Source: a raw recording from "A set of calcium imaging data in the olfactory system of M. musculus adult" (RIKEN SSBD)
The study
Two-photon GCaMP imaging in living adult mice of olfactory sensory neurons, their axon terminals in olfactory bulb glomeruli, and mitral/tufted cells. The experiments compare activity during nasal airflow (natural breathing, artificial sniffing or continuous flow) and during odors at several dilutions.

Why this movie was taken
It is one odor recording of that collection. The mouse is tracheotomized, with artificial sniffing (one cycle per 0.6 s, inferred). GCaMP3 reports calcium in mitral/tufted cells, inferred to be dendrites in glomeruli. Odor: enanthaldehyde, 1:100 (from the file name). Stimulus times are not recorded; onset near 55 s is inferred from signals in sampled trials of the series, and offset is unknown. Both panels show the same 509 x 509 µm field (1.99 µm per pixel). Left: fluorescence, gray. Right: dF/F against the mean of 48-53 s: black no change, red +30%, yellow +80%, white +150% or more, blue -25%, cyan -50%. 88 frames, 0.429 s apart, 3-frame running mean, cover 39.9-77.3 s of 81 s. No motion or bleaching correction; single sniffs are not resolved and flicker may be aliasing.

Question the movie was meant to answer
Does mitral/tufted cell calcium change around the inferred odor time, and if so where, when and in which direction?

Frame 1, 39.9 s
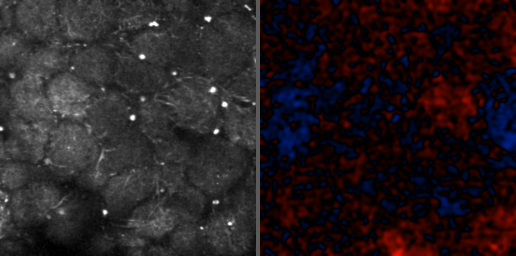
The mitral and tufted cells of this olfactory bulb send apical dendrites into glomeruli, the rounded compartments roughly 55-110 µm across that tile the field. GCaMP3 labels the dendrites as a fine haze with some brighter filaments, while the dark seams between compartments are probably periglomerular cells and other tissue lacking the sensor. From other work, each glomerulus collects axons of sensory neurons expressing one odorant receptor. Those axons release glutamate onto the tufts, and local interneurons shape the result through inhibition, so tuft calcium can rise or fall. Artificial sniffing keeps air moving through the nose, and airflow alone can drive sensory neurons mechanically. Enanthaldehyde, a seven-carbon aldehyde, should therefore act on a network that is already active, exciting some glomeruli and perhaps suppressing others.

About 15 s before the inferred odor onset, the tufts show only modest departures from their 48-53 s reference. Some of these fill glomerulus-sized patches: one glomerulus sits about 7% above reference, while its neighbour at the field edge sits about 6% below it. Their shape suggests spontaneous or airflow-driven activity shared within a glomerulus, although slow drift or aliased sniffing could also contribute. The fine mottling elsewhere is mostly noise. Any odor response must stand out from this uneven baseline.

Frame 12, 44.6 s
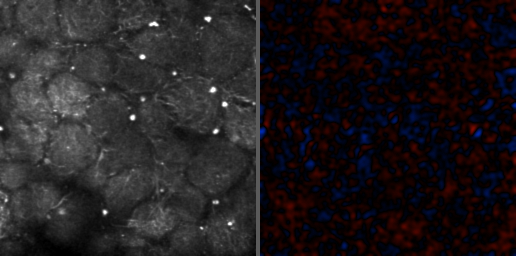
The tufts keep fluctuating before the inferred odor time, then settle close to their reference calcium level, with no lasting change. The edge glomerulus that was below reference recovers within about a second, and its raised neighbour fades over the next second or two. A group of tufts in the corner nearest that edge stays raised for about 4 s, by roughly 10% overall and 20% at its peak, before returning almost to baseline by 44.6 s. The upper-left glomerulus rises alone to about +10% at 43.8 s and is back at reference two frames later.

Different glomeruli rise and fall at different times, so a single field-wide brightness or focus change cannot explain it all. Probably, ongoing sensory input, including airflow-driven input, and local inhibition shift the shared drive to each glomerulus's mitral and tufted dendrites. Aliased sniffing could account for the brief swings, but less easily for the 4 s elevation; slow focus drift remains possible there. Paired rises and dips beside bright puncta reflect slight tissue movement, not calcium. A convincing odor response should be larger, or outlast these fluctuations.

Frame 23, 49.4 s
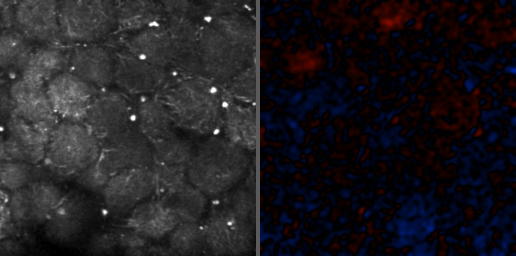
The mitral and tufted tufts are still fluctuating one glomerulus at a time, with no sustained change before the inferred odor time. A large glomerulus near the right edge rises over 45.5-46.8 s and is back near reference by 47.6 s. A glomerulus on the upper left dips at 45.5 s, rises at 47.6 s, relaxes, then rises again at 49.4 s. The filament-rich glomerulus near the lower edge is raised at 45.5 and 48.5 s but below reference at 49.4 s, while tufts at the upper edge are raised.

All these swings stay within about 10% of reference, and opposite signs at the same moment argue against uniform brightness drift. Each glomerulus's dendrites probably share fluctuating receptor-neuron input and local inhibition. Sniff-locked calcium is a strong alternative: sampled every 0.429 s, a 0.6 s sniff would alias to a roughly 1.5 s rhythm, weakened but not removed by averaging. Glomeruli with different sniff phases could then appear to alternate.

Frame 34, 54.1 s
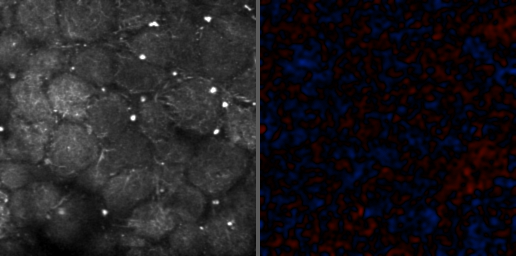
The mitral and tufted tufts keep fluctuating glomerulus by glomerulus, with no clear odor response yet. Calcium lies near reference at 50-52 s, partly by construction, since those frames help define the reference. The upper-left glomerulus, raised at 49.4 s, is about 7% below reference at 51.9 s and still about 6% below at 54.1 s. At 53.2 s the large glomerulus near the right edge and the filament-rich one near the lower edge rise together, each by about 5%. By 54.1 s the former remains slightly raised, while the latter has fallen back to or slightly below reference.

The upper-left dip outlasts one 1.5 s alias cycle, so aliasing alone explains it less well. Weaker receptor-neuron input or stronger local inhibition is a likelier cause, though slow drift remains possible. The paired rise may reflect shared airflow drive. It is no larger than the right-edge glomerulus's rise at 45.5-46.8 s, so it is not yet evidence of enanthaldehyde.

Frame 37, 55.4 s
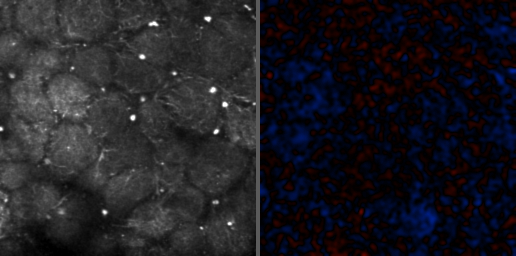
The mitral and tufted tufts show no clear odor response as the inferred onset passes, and the small changes lean mostly toward lower calcium. The large glomerulus near the right edge fades to about reference by 55.4 s, so its rise was another brief fluctuation. The filament-rich glomerulus near the lower edge dips at 54.1 s, returns near reference, then dips again at 55.4 s. That spacing is close to the 1.5 s alias of sniffing. Since 39.9 s a weak 1.5 s rhythm of 1-2% has in fact run through many tufts, strongest in the left-side, right-edge, filament-rich and small lower glomeruli and nearly absent from others, while tissue motion lacks it. Averaging shrinks it about fivefold, so these tufts probably already carry a sizeable airflow-driven signal with each sniff. In awake mice, airflow likewise contributes to basal glomerular activity [PMC13116878].

The upper-left glomerulus stays a few percent below reference, and by 55.4 s neighbouring tufts on the left, including its brighter lower neighbour, have joined it. This persistent dip probably reflects weaker receptor-neuron input or stronger local inhibition, though drift remains possible. It began before 55 s and stays within about -8%, so it cannot be called enanthaldehyde-evoked suppression.

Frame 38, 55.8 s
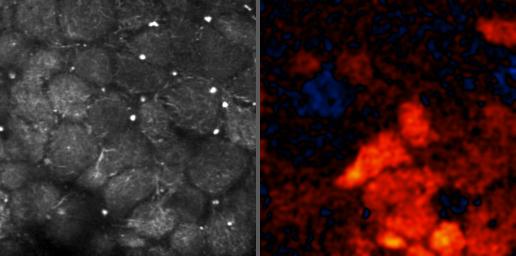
The mitral and tufted cells now respond clearly, most likely to enanthaldehyde: within one frame, calcium rises in a cluster of neighbouring glomeruli from mid-field to the lower edge, plus one in the upper-right corner. Many reach roughly +25-35%, and the base of the bright dendritic bundle and two glomeruli at the lower edge reach about +45-50%, well beyond the roughly 10% fluctuations before. The filament-rich glomerulus switches from a dip to a rise. Bright puncta stay in place and the increases follow glomerular borders, so movement is an unlikely cause.

Odor-bound receptors probably drive sensory axons to release glutamate onto these tufts, depolarizing them and letting calcium in. Different strengths would reflect receptor affinity and local inhibition; the weak haze between strong responders could include out-of-focus light. One small glomerulus within the cluster stays at reference. The upper-left glomerulus, low for the past 4 s, turns to about +10%, so its pre-odor dip was not the start of suppression; its brighter lower neighbour still sits about 5% below reference. Averaging blurs the onset by about one frame, so the order of recruitment cannot be read.

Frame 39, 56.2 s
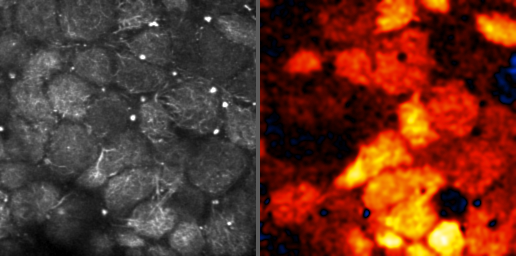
The odor response strengthens and spreads: more mitral and tufted tufts join, and early responders climb from about +25-45% to +55-85%, with one lower-edge glomerulus above +100%. Two glomeruli at the upper edge reach roughly +55-60% from near reference, while an upper-middle group, the upper-left glomerulus, the large glomerulus right of mid-field and one at lower left reach about +30-35%. Receptors probably keep driving glutamate release, with less sensitive glomeruli crossing threshold later; averaging, however, also turns an abrupt onset into a ramp.

Recruitment order is now partly readable. If scanning runs downward, upper tufts were sampled earlier in each frame, which could make them seem late. Yet neighbours on the same scan lines differ: the mid-field glomerulus led the large one beside it, at about +30% against +3% in the previous frame, suggesting real latency differences.

The bright neighbour below the upper-left glomerulus rises just above reference, weakening the case for odor-evoked suppression there. The small glomerulus in the cluster stays at reference while all around it rises, and a narrow patch at the upper right margin stays low, as it already did before odor.

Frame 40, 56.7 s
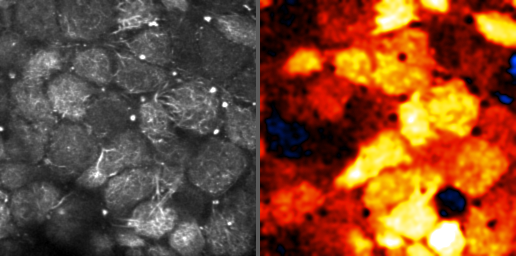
Mitral and tufted tufts carry the odor response higher, but at different speeds. The large glomerulus right of mid-field more than doubles, from about +30% to +80%, and the upper-middle group climbs from about +35% to +65-70%. The mid-field glomerulus passes +100%, and one at the lower edge reaches about +150%, the top of the scale. The broad glomerulus between the dendritic bundle and the filament-rich tuft, among the first to respond, gains little, from about +55% to +70%. Late starters are thus catching up, probably because their receptor neurons fire later or their tufts need more glutamate to overcome local inhibition; slow GCaMP3 kinetics and averaging also stretch the rise.

The bright glomerulus below the upper-left one now reaches about +25-30%, so its earlier dip was not lasting odor suppression. The small glomerulus within the cluster stays about 2% below reference. That is within its pre-odor range, so suppression is not yet shown, but stray light from its rising neighbours should have lifted it; a small loss of its own drive, or local inhibition, may be hidden there. A left-side patch dips equally little, and tufts there were already low before odor.

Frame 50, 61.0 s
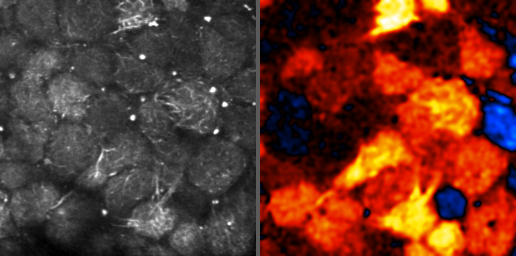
The odor response peaks around 57.1-57.5 s, then the mitral and tufted tufts diverge glomerulus by glomerulus. The upper-right corner glomerulus fades first, from +100% to nearly reference by 58.4 s. The mid-field glomerulus falls from above +100% to about +35% by 61.0 s, while its large neighbour, slower to rise, peaks near +115% and still holds about +60%. The upper-edge glomerulus stays near +120% and the small lower-edge one near +95%. Lower-left tufts settle near +40%, the upper-right glomerulus is still creeping up to about +35%, and the upper-middle one sinks to about +25% at 59.7 s, then starts up again. This staggered timing probably reflects different receptor-neuron adaptation and local inhibition; odor offset alone would not readily explain the late rises.

Suppression now emerges clearly. The right-edge glomerulus beside the large responder is first excited to about +30%, crosses below reference at 58.8 s and reaches about -23% by 61.0 s; a patch farther down the same edge follows, from +20% to -11%. The small glomerulus within the cluster slides below its pre-odor range after 58 s, to about -11%. Delayed GABAergic inhibition is plausible, but loss of ongoing sensory drive fits too: elsewhere, suppressed mitral/tufted calcium is nearly always accompanied by reduced glutamate input [PMC8059884].

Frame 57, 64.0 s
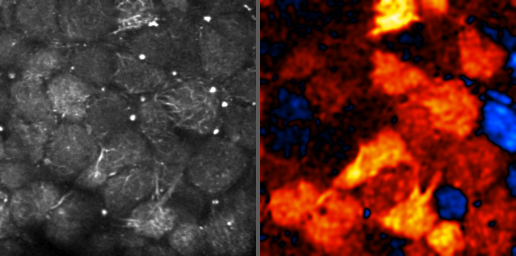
The mitral and tufted cells are in a slow, uneven decline rather than a shared shutdown. The upper-edge glomerulus eases from about +120% to +100%, the filament-rich lower-edge one from about +80% to +60%, and the large one right of mid-field from about +60% to +40%. The large glomerulus near the right edge loses about half its rise, yet the lower-left pair holds near +35-40%, and the upper-middle one climbs back to about +50% at 63.1 s before easing. That mixture suggests odor drive persists while receptor-neuron adaptation and local inhibition trim glomeruli differently; a slow odor washout is harder to reconcile with the renewed rise.

Process-like extensions of the filament-rich tuft stay raised and fade with it. They are probably apical dendrites, whose calcium could come from back-propagating spikes.

The suppressed right-edge glomerulus stays near -24% and the small one near -13%, although neighbouring excitation weakens. Inhibition therefore does not simply track neighbours' tuft calcium; sustained GABAergic inhibition, or ongoing input already silenced, would fit. The left-side patch stays within a few percent of reference, so its dip remains ambiguous.

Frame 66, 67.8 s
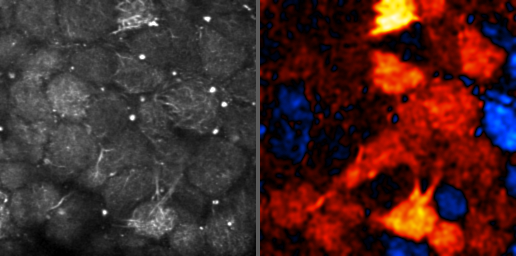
The mitral and tufted cells keep declining slowly until about 67.4 s, when a subset of glomeruli abruptly loses much of its calcium. In one frame, the tuft with the bright dendritic bundle drops from about +40% to +27%, the base of the bundle from +56% to +30%, and the lower-left pair loses about 40%. The broad glomerulus below the bundle goes from weakly raised to about reference. The filament-rich tuft, on overlapping scan lines, holds near +50%, and the upper-edge one stays near +110%, so a field-wide brightness change is unlikely.

This could be the first sign of odor offset: receptor-neuron drive falls, and weakly driven tufts drop first. A sudden bout of local inhibition would look the same, and the next seconds should separate them.

The right-edge and small suppressed glomeruli stay low without rebound. During this long suppression they also lose most of their 1.5 s aliased sniff rhythm: it falls from about 2% to 0.2% in the right-edge glomerulus and from 1-2% to 0.4% in the small one, while the bundle's tuft, which had almost none, gains about 4%. Odor has thus moved the sniff-locked signal from some glomeruli to others, which fits silenced airflow-driven input, though strong inhibition could also flatten it. A lower-edge patch beside the filament-rich tuft dips gradually, and the left-side patch only wavers within a few percent of reference.

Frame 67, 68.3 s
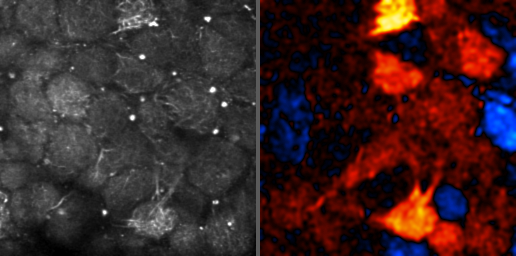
The mitral and tufted cells continue the rapid fall that began at about 67.4 s, and it now clearly includes strong responders. The large glomerulus right of mid-field drops from about +28% to +15% in one frame, after taking seconds to lose a similar amount earlier. The tuft with the bright dendritic bundle fades to about +20%, the lower-left pair approaches reference, and even the upper-edge tuft turns down, from about +110% to +90%. The upper-middle and filament-rich glomeruli lose less, to about +30% and +47%.

Such a multi-glomerular drop without recovery favours odor offset over a brief bout of inhibition: glutamate release probably falls and the dendrites clear calcium. Two repeat recordings of this field fall at 67-68 s as well, so the drop is tied to the trial's timing and puts the drive at about 12 s long. GCaMP3 decay and averaging would spread even an abrupt stop over several frames.

The right-edge and small suppressed glomeruli remain low, so their inhibition or loss of ongoing drive has not visibly lifted. The patch farther down the right edge behaves differently: it jumps from about -17% to -4% as its neighbours fall, so release from suppression may begin there.

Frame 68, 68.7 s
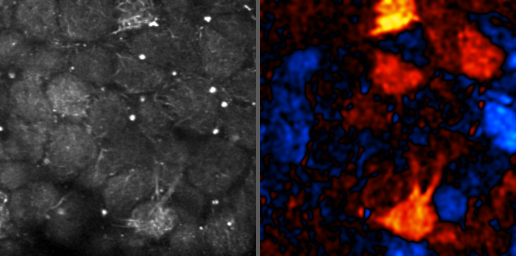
Odor-driven excitation is now collapsing across the mitral and tufted cells, weak or strong, while a few tufts turn the other way. The large glomerulus right of mid-field and the tuft with the bright dendritic bundle fall from about +15-20% to reference, and the small lower-edge glomerulus fades to about +20%. The upper-edge tuft, still the most active, has lost about a third in two frames and stands near +75%; the filament-rich one is near +38% and the upper-middle and upper-right ones near +24%. Their lead probably reflects a higher starting level and, in the filament-rich and upper-right tufts, a slower fall.

The upper-left glomerulus, which odor had driven above +80%, drops below reference to about -14%, deeper than any pre-odor dip, and the left-side patch falls to about -11%. Both also sink at this moment in two repeat recordings, so this is probably a real undershoot: persisting inhibition, or weakened airflow-driven input.

In contrast, the patch low on the right edge passes from suppressed to about +17%, and the broad glomerulus below the bundle turns up from reference to about +8%. Opposite signs rule out uniform dimming and suggest the first off responses. The larger right-edge glomerulus and the small lower one show no rebound yet. As the haze clears, the filament-rich tuft's processes stay raised, so their calcium is not just neighbours' stray light.

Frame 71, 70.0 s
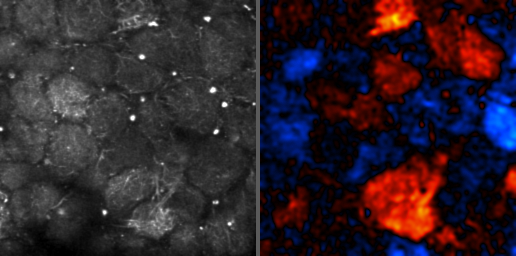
A new wave of mitral and tufted activity grows as the odor response falls elsewhere. The patch low on the right edge leads, climbing from about +17% at 68.7 s to +37% at 70.0 s. The broad glomerulus between the bundle and the filament-rich tuft follows, from about +8% to +25%. This is the same glomerulus that joined the response at onset, faded through the odor period and reached reference as the fast fall began, so it is active at onset and again after the drop. Both rises are steady and larger than pre-odor fluctuations.

Meanwhile, the upper-edge tuft drops from about +75% to +47% and the upper-middle one to about +13%. The large glomerulus right of mid-field slips just below reference, and the upper-left glomerulus sinks to about -19%. These opposite changes argue against a field-wide brightness shift.

If odor has ended, the late rise could be an off response: inhibition lifts, inhibited tufts rebound, or airflow-driven sensory input returns. Consistent with this, the small suppressed glomerulus beside the filament-rich tuft recovers from about -15% to -3%. The right-edge suppressed glomerulus stays near -28%, so any release is local, while the undershoots suggest persisting inhibition or reduced airflow-driven input.

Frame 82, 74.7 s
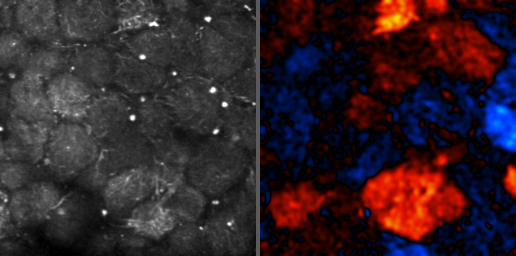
The late wave of mitral and tufted activity recruits more glomeruli and then persists, while parts of the original odor response keep fading. The small glomerulus beside the filament-rich tuft, suppressed during the odor response and near reference at 70.0 s, rises to about +10% by 70.9 s, +18% by 72.6 s and +21% by 74.7 s. It fills to its own border while its neighbours hold steady or ease, so stray light is unlikely. The broad glomerulus peaks near +44% at 72.1 s and eases to about +30%, while the patch low on the right edge holds near +45%. One of the lower-left pair climbs to about +20%, and the smaller upper-edge glomerulus, which had fallen to reference, climbs to nearly +30%.

A passage from suppression to excitation fits lifted inhibition plus rebound or renewed airflow drive. Falling odor concentration relieving depolarization block in sensory axons is another possibility. Seconds-long rises exclude simple sniff aliasing.

Meanwhile, the upper-middle and upper-right glomeruli fade, and the left-side dips shallow. The main upper-edge tuft sinks to about +35% at 72.6 s, then rebounds to about +55%, so its decline has paused. The right-edge glomerulus stays near -26%, showing that recovery is not shared.

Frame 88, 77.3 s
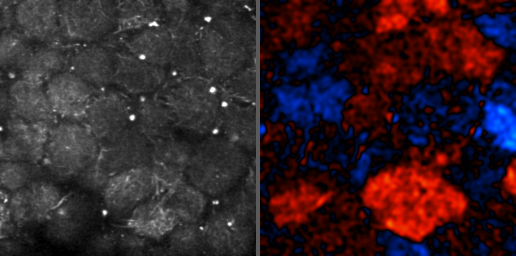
The mitral and tufted cells end the movie without a shared return to baseline. The upper-edge tuft, the longest-lasting strong responder, resumes its decline, from about +50% to +22%, as expected if residual odor drive is finally running out. The filament-rich tuft eases to about +25%, and the broad and small late-wave glomeruli beside it hold near +25%, so the three now look almost equally active. Since about 70 s the 1.5 s aliased sniff rhythm has returned to the small glomerulus at about its pre-odor size, and it is stronger than before odor in the broad one and in the patch low on the right edge. Their late activity is therefore coupled to sniffing, which favours renewed airflow-driven input, perhaps with residual odor, over a purely intrinsic rebound.

The bright glomerulus below the upper-left one falls from about -4% to -11%, together with its left neighbour. This is slightly deeper than its pre-odor dips, so ongoing fluctuation and a weak delayed loss of drive both remain possible. The upper-middle glomerulus rises to about +16% at 76.4 s and then eases, another brief swing. The right-edge glomerulus remains near -25%, almost 20 s after its suppression began, and its sniff rhythm has not returned, as expected of lasting inhibition or lost airflow drive. Lateral drift is under 1 µm, so movement is an unlikely cause.

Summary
Each glomerulus pools receptor-neuron input onto the tufts of its mitral and tufted cells, and local interneurons reshape that input. From 39.9 to 55.4 s, tuft calcium fluctuated glomerulus by glomerulus, mostly within ±10%. A weak 1.5 s rhythm, the alias expected of a 0.6 s sniff, shows that part of this is probably airflow-driven.

At 55.8 s many glomeruli rose nearly together, and the activity peaked at 57.1-57.5 s, with the strongest reaching about +150%. Others joined one or two frames later, consistent with differences in receptor sensitivity and inhibition. The right-edge glomerulus rose to about +30%, then fell below reference at 58.8 s and reached about -25%. A small lower glomerulus sank to -10 to -15% after about 58 s.

Excitation declined unevenly, then dropped quickly in most glomeruli at 67.4-68.7 s, probably marking odor offset; the upper-left glomerulus undershot to about -20%. From 68.3 s a late wave raised a patch low on the right edge, then the broad glomerulus beside the filament-rich tuft, then the small, formerly suppressed one. At 77.3 s these remained raised, while the right-edge glomerulus stayed suppressed.

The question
Largely answered. Mitral/tufted calcium clearly changes near the inferred odor time, in both directions. Frames at 55.4, 55.8 and 56.2 s show the abrupt onset. The 61.0 s frame shows widespread excitation, strongest in the upper-edge, small lower-edge and filament-rich glomeruli, alongside suppression in the right-edge and small lower glomeruli. Frames at 68.3, 70.0, 74.7 and 77.3 s show decay and late activity. The left-side dip during the response is ambiguous, no larger than pre-odor dips, but it deepens as excitation collapses. Two repeat recordings of the same field show the same pattern: onset within about a frame at 55.4-55.8 s, collapse at 67-68 s, the same suppressed glomeruli and the same late wave. The response is therefore locked to the trial. Without a stimulus record or blank-air control, enanthaldehyde is the likely cause rather than a proven one, and offset is a guess.

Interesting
1. Three glomeruli become active after the collapse in a fixed order. The patch low on the right edge and the small lower glomerulus pass from suppression to about +45% and +20%, and the broad one rises a second time. Their sniff rhythm returns or strengthens as they rise, which favours renewed airflow-driven input, though released inhibition or axons recovering from depolarization block remain possible. The sequence is well supported, the mechanism uncertain. Test with timed odor pulses, GABA-receptor blockers and imaging of the axon terminals.

2. The right-edge glomerulus is excited briefly, then stays near -25% for almost 20 s and loses its sniff rhythm. Odor may silence its airflow-driven input; in other work, suppressed mitral/tufted calcium nearly always came with reduced glutamate input [PMC8059884]. Lasting inhibition is the alternative. The fall and its persistence recur in both repeats, so they are well supported. Test by imaging its sensory axons, and by pausing airflow with and without odor.

3. The upper-left glomerulus reaches about +85% during odor and undershoots to about -20% after it, deeper than its pre-odor dips and recovering slowly. Adapted receptor neurons that no longer follow airflow, or lingering inhibition, could explain it. It recurs in both repeats. Test with odor pulses of different length and dilution, and with paired imaging of axons and tufts.

